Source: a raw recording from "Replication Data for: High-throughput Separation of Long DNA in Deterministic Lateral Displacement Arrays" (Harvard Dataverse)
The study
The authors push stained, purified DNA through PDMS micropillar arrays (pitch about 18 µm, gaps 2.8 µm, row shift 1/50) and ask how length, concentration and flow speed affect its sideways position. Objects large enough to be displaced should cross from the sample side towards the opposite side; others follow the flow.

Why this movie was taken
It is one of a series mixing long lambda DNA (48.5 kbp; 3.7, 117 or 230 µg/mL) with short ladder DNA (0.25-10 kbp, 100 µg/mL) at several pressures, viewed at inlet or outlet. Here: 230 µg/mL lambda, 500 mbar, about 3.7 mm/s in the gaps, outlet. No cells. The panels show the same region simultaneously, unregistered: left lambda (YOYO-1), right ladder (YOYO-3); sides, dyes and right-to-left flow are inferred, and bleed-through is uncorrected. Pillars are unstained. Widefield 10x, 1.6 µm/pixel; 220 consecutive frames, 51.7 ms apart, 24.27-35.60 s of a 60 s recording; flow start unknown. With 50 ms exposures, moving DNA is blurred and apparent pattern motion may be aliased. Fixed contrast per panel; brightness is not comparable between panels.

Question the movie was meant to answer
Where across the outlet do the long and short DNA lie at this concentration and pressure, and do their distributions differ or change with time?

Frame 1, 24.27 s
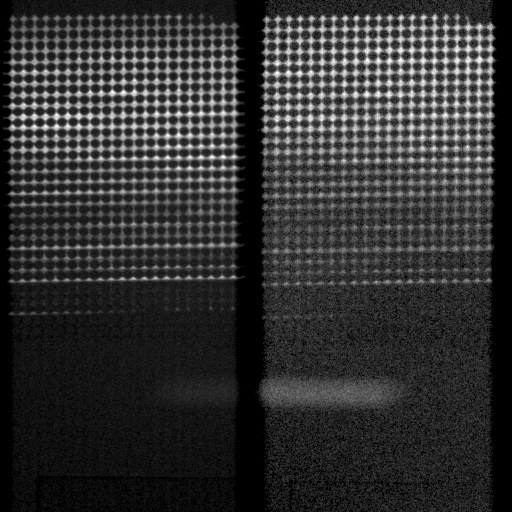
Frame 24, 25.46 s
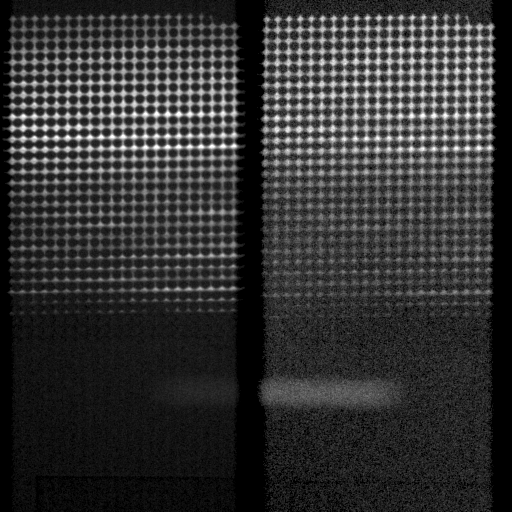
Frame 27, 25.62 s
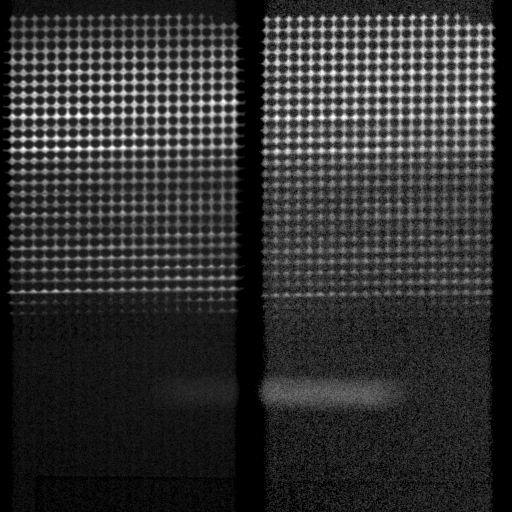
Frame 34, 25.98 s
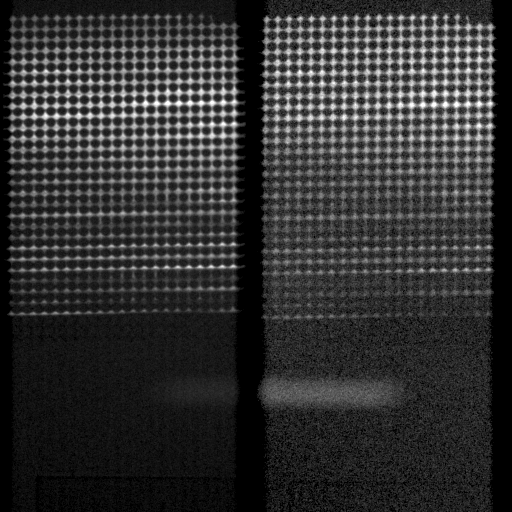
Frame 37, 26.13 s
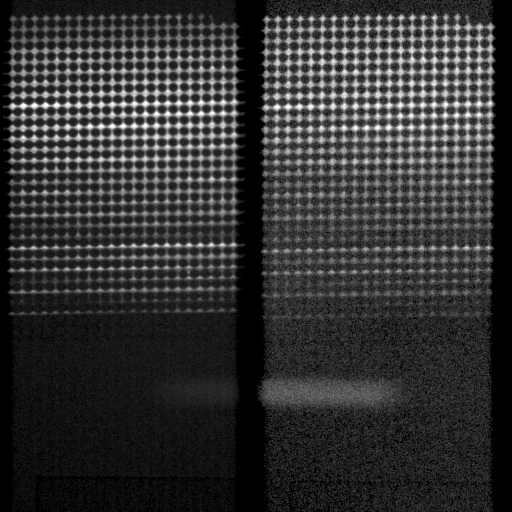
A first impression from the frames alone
Lambda in outer lanes hugs the sample-side pillars, with a flat far edge and small peaks pointing into the gaps toward the sample wall. Seen: in sparse lanes (24.27, 27.79, 29.08, 32.24 s) the signal is a thin strip with a flat side facing away from the wall and a peak at each opening toward the wall, so it does not fill the pore symmetrically. Established: when pillar lines tilt relative to the mean flow, fluid leaks across the lines, and bumped objects are pressed against the pillars on the side toward which it leaks. Inference: for leftward flow with lines tilting away from the sample wall, the leak is toward the wall, so the shape would be a pore-scale signature of lambda in bumping mode, with the peaks showing molecules drawn part-way into the leak gaps. This could report displacement from the outlet alone.

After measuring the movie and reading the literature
Displaced DNA fills mainly one pore side
In the outer lanes of this pillar sorting device, long DNA sits mainly in the half of each pore nearer the side it came from, in 10 of 10 lanes of this movie, as expected if pillars hold DNA back while fluid leaks past, though edges of undisplaced DNA streams look partly similar.

Said first: the decisive tests cannot be run with these files. There is no flow or tilt reversal, no dye or ladder alone at the outermost position, and no inlet view. And one control partly counts against the reader: the edge of an undisplaced stream is one-sided too.

In a lateral-displacement array the pillar lines are slightly tilted from the flow and a little fluid leaks across them in each row. An object that does not follow the leak stays on its side of the line. The reader proposed that this shows inside single pores of the outer lanes, as a strip with a flat far side and peaks towards the sample wall.

The shape is real. With static light and neighbouring lanes regressed out, 10 of 10 outer lambda lanes are one-sided, in both halves of the movie, against 0 of 8 inner lanes. It spans the field width and remains in frames where the wall-side lane is dimmer. Synthetic symmetric pores with a steep edge give zero, so folding and regression did not create it.

It repeats in 10 of 10 outer lanes at 117 ug/mL, 500 mbar, and 10 of 11 at 230 ug/mL, 50 mbar. In dilute lambda at 50 mbar it holds in 5 of 5 lanes of the displaced band but only 1 of 9 other lanes, some of opposite sign. The dilute band argues against a purely concentrated-polymer cause; its lane-to-lane changes argue against optics.

In the undisplaced 3000 mbar stream, 3 of 8 lambda-panel and 3 of 6 ladder lanes are one-sided, at its edge. There the wall-side arm is full and the cross-gap crossed in every lane (gap 0.21 or more), as in a synthetic full pore; in the main outer lanes the arm is about a quarter of maximum and the gap 0.03. This difference favours bumping, but it is not a clean test: symmetric inner lanes often have low passage, and 3 of 5 dilute displaced lanes do not.

The geometry fits: a shear of about 1.2 degrees, near the designed 1/50, puts the leak towards the sample wall if flow is leftward, which is inferred. Hugging of pillars is only weakly shown.

I give bumping-mode occupancy about 65%, with an edge contribution. The claim covers these outer lanes in four movies of lambda, no wider. The source plots only device-wide distributions and single-molecule conformations; the bumping principle is textbook. What is left is a measured pore-scale picture of a known mechanism.

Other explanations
(a) Stream edge / buffer from the far-side lane: any tracer with an empty neighbour lane gets a dark far half-pore. Seen: undisplaced edge lanes A 0.28-0.59. Against as sole cause: its wall arm and gap are full, and in the main movie A holds across ten lanes and in frames where the wall-side lane is dimmer. About 0.2 as sole cause; likely a contributor.
(b) Optics (pillar tilt, off-axis shading): mean A drifts slightly with y in ladder alone, and no ladder-only control exists at y>210. Against: dilute-lambda time-regressed A differs between lanes 11 px apart (0.97 at y=228, 0.35 at 217) and the effect remains in the camera-tilted movie. About 0.07.
(c) Viscoelastic dead zones or lateral symmetry breaking: would need concentrated DNA; the dilute band is also one-sided (5 of 5). About 0.08.
(d) Ladder carried with lambda: the right panel repeats the shape but bleed-through is uncorrected, so it is not a separate witness.

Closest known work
Nearest opened: PMC9611613 (same data): single T4 blobs between pillars and displacement mechanisms, no pore-side occupancy. PMC7770818 (opened at passages): DLD review; particles wider than the first streamline are bumped by the pillar into the next streamline; same principle, for particles. PMC10603618 (opened at passages): concentrated DNA in pillar arrays, deadzones depleted of DNA and non-symmetric vortex pairs; triangular pillars, viscoelastic cause. PMC10893274 (opened at passages): DNA waves in quadratic and hexagonal arrays; no leak asymmetry found. PMC6915452 (opened at passages): flow asymmetry along the flow at higher Re; the source estimates Re up to about 0.1. LEFT AS NEW: only the measured one-sided pore occupancy of a DNA stream, growing from inner to outer lanes. Nine searches, open literature only.

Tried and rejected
Time-averaged A alone: pillar background and a small y-drift, so regression on lane brightness was added. Regression in the ladder-only panel (dilute 50 mbar): upper lanes hardly fluctuate (sd 0.3-0.5), so only the mean is used; one of its lanes passed the threshold (A 0.55, y=231), most likely lambda bleed-through. Cross-gap passage as a stand-alone test of bumping: rejected, since symmetric inner lanes and dilute lambda do not follow it. Neck-to-pillar offset: too coarse. Could projection, averaging or excerpting produce it? Folding and regression do not (synthetic test). Widefield depth averaging and 50 ms blur hide individual molecules, so the time-averaged shape says nothing about single paths. The excerpt is 11.3 of 60 s; both halves agree in 10 of 10 outer lanes, other times are unknown.

